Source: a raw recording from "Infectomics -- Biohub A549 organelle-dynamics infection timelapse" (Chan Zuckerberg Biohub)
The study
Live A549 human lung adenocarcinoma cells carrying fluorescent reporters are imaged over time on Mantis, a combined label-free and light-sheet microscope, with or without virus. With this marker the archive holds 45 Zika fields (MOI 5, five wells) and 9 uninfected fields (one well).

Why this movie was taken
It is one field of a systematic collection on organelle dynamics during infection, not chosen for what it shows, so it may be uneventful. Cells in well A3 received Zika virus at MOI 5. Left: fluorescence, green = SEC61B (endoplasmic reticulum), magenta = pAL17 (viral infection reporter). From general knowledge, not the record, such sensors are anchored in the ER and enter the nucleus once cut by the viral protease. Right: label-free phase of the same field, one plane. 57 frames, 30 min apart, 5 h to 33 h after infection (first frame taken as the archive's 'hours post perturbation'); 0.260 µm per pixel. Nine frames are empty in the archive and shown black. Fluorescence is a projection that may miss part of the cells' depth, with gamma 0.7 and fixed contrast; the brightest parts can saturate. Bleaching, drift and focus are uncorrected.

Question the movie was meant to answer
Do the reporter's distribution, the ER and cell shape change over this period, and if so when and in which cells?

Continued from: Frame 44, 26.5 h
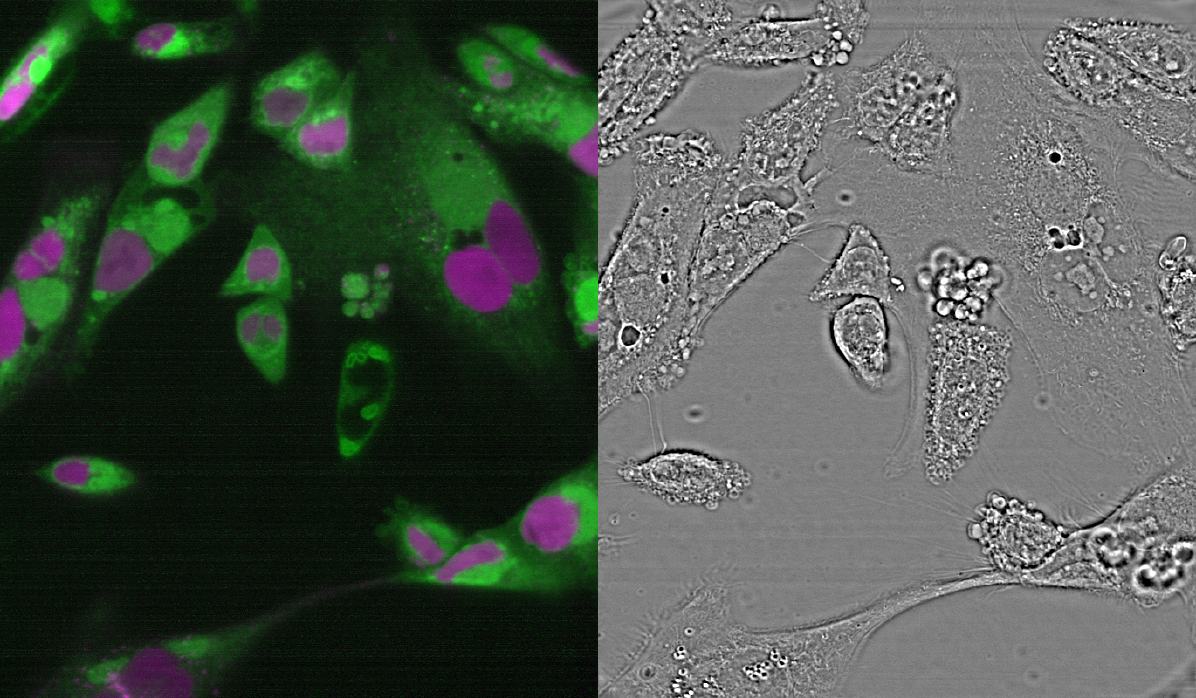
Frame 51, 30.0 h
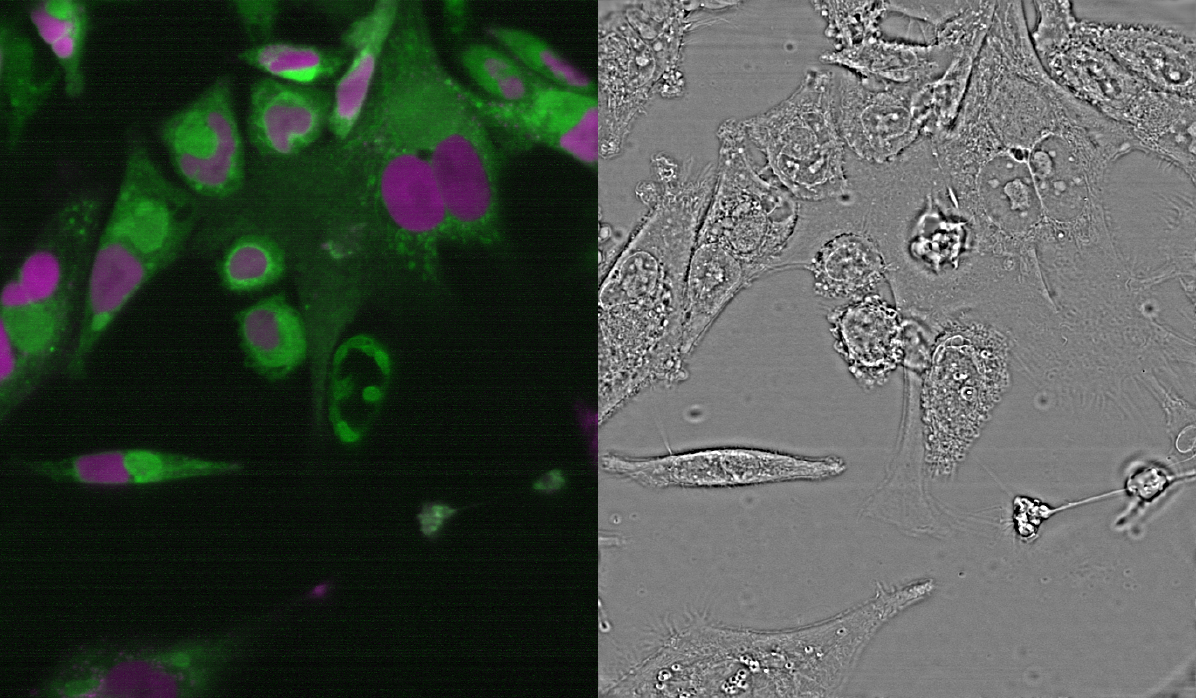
Death and detachment now thin out this infected culture. The blebbing cell at the lower right collapses within 30 min, settling the 26.5 h question toward fatal injury: by 27.0 h two pAL17-bearing round bodies remain with little SEC61B, probably apoptotic nuclear fragments. By 27.5 h its neighbours have left or detached, and the process linking them to the bottom cell breaks and recoils. A refractile cluster later becomes two strand-linked remnants, but whether the adjacent cell died or migrated is unclear. The dead cell above the central one shrinks into spiky debris. SEC61B-positive cells covered about half the field at 19.5 h but only about a third at 30.0 h, whereas uninfected fields fill in over the same hours; infection probably drives the loss, although no single death can be assigned to it.

In the clustered cell, large ER-free vacuoles at the contact with its upper neighbour swell and then close by 30.0 h. The tapered cell's daughters draw their edges in and the lower one blebs, yet both keep nuclear pAL17, so this is stress or contraction rather than mitosis.

The large binucleate cell's nuclear pAL17 dims somewhat as its nuclei spread by about a tenth, while SEC61B puncta gather beside them, perhaps ER fragmentation. The central cell broadens and its ER loops condense into smoother bodies, so the hollow form was partly reversible.

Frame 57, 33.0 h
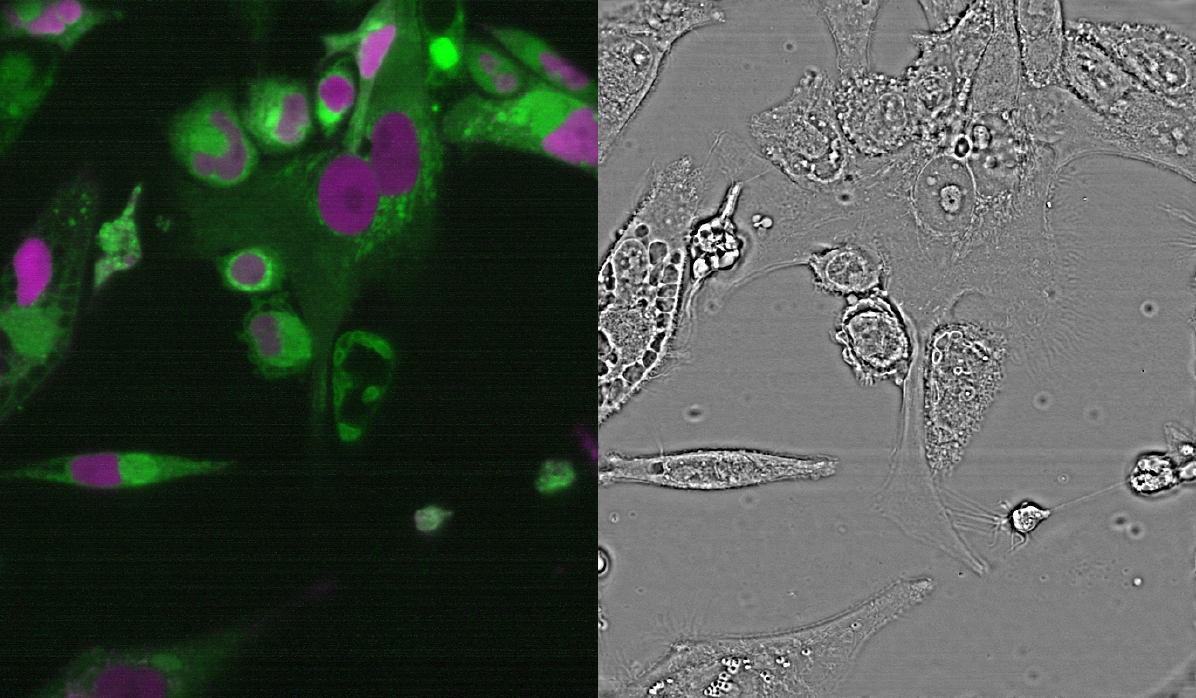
The clustered cell dies abruptly, while the left-edge cell begins its most extensive vacuolation yet. The clustered cell is spread at 30.0 h but a cluster of blebs by 30.5 h; its pAL17 shrinks to small bodies, probably nuclear fragments, and the blebs then collapse into spiky debris, as expected of apoptosis. Its ER mass preceded death, but does not show its cause.

In the left-edge cell, small vacuoles line the margin at 30.5 h, multiply by 31.0 h and pack the cytoplasm from 31.5 h, leaving SEC61B in thin walls and one dense mass beside a nucleus that keeps strong pAL17. Zika causes ER-derived vacuolation in other cells (PMC6971992), and vacuole-packed cells also appear in another infected well but not in the uninfected fields compared; swollen endosomes would look similar.

The remnant of the cell that died above the central one moves onto the large binucleate cell, lies over a nucleus at 31.0 h and then breaks down from view, so the debris may have been engulfed or carried over its surface. That cell's SEC61B bodies beside the nuclei multiply and coarsen, and its nuclear pAL17 persists. The lower tapered daughter stops and resumes blebbing, so its stress is not yet fatal.

By the end, nuclear reporter and concentrated ER distinguish this field from uninfected ones, so infection is the likely cause of both; death and vacuolation overlap with them only partly.

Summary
SEC61B marks the ER, where Zika makes and cleaves its polyprotein. pAL17, if it is an ER-anchored sensor, should enter the nucleus once the viral protease frees it. At 5 h pAL17 is mainly cytoplasmic and punctate. From about 9.5 to 10.5 h it rises in several nuclei together; in the crescent-shaped cell it doubles between 9.5 and 13 h, while its cytoplasmic signal falls. The median nucleus-to-cytoplasm ratio of measurable nuclei climbs from about 0.9 at 5 h to 2 at 10.5 h, 3.5 at 15 h and above 5 from 21.5 h on most samplings. In three uninfected fields it shows no such climb, staying near or below 1 in two of them.

The cells meanwhile keep crawling and dividing (11.5, 18, 22.5, 24 h). Mitosis briefly empties nuclear pAL17 before daughters re-import it. The ER follows cell shape at first, but dense juxtanuclear SEC61B masses become common, often against indented nuclei. The lower-right daughters die by 24 h, the cell capping the central one by 26.5 h, and others up to 30.5 h, including the clustered cell. The left-edge cell vacuolates from 30.5 to 31 h and is packed with vacuoles by 31.5 h.

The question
Yes for all three, at different times. Reporter distribution changes first, from 9.5 to 10.5 h in the elongated, crescent-shaped and binucleate cells and one upper-right cell. The binucleate nuclei are then hidden under ER until 17.5 h. The left-edge cell climbs slowly to the end, and the cell above the clustered one stays low until it divides. The central SEC61B-rich cell has too little pAL17 to be scored. The ER follows: dense bodies are as rare as in uninfected fields at 5 h, but cover about 3% of the ER-positive area at 15 h and 4% at 24 h, against 1.4% or less without virus. Scattered bodies then a juxtanuclear mass in the left-edge cell resemble Zika replication compartments (PMC10754076). Shape changes throughout through migration and mitosis; net cell loss appears late, as cover falls from half to a third of the field while uninfected fields fill in. Infection is therefore the likely cause of reporter and ER changes, and probably of the loss. Blebbing and single deaths also occur without virus. Viral protein was not stained, and the uninfected fields share one well.

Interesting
1. Cells with nuclear pAL17 still divide, and mitosis resets the signal (20.5–22.5 h, 22.5–25 h). Infected cells are therefore probably not all arrested, and single-time scoring could miss them. I am confident of the divisions, fairly confident of infection. A chromatin marker, an uncleavable reporter and NS3 staining would test this.

2. The central SEC61B-rich, pAL17-poor cell recovers from blebbing at 10.5 h, gathers ER patches from 15.5 h and compact bodies from 18 h; these turn hollow (24–26.5 h) and partly remain at 33 h. Similar pAL17-poor cells form ER bodies in another infected well but look more even in uninfected fields, so the reporter may miss infection in such cells. Moderate confidence. Viral RNA or NS3 staining, electron microscopy, and uninfected cells sorted by SEC61B level would separate this from overexpression.

3. Vacuoles come and go in the binucleate and left-edge cells (10.5–19.5 h) and in the clustered cell before it dies, then pack the left-edge cell from 31.5 h. Isolated vacuoles occur in uninfected cells, packed ones only in infected fields seen here. Fluid regulation may fail late, in endosomes or ER. The reversibility is well supported, the origin is not. Dextran uptake, LAMP1 and an ER-lumen marker would identify them, and PIKfyve inhibition in uninfected cells would show whether swollen endosomes look alike.

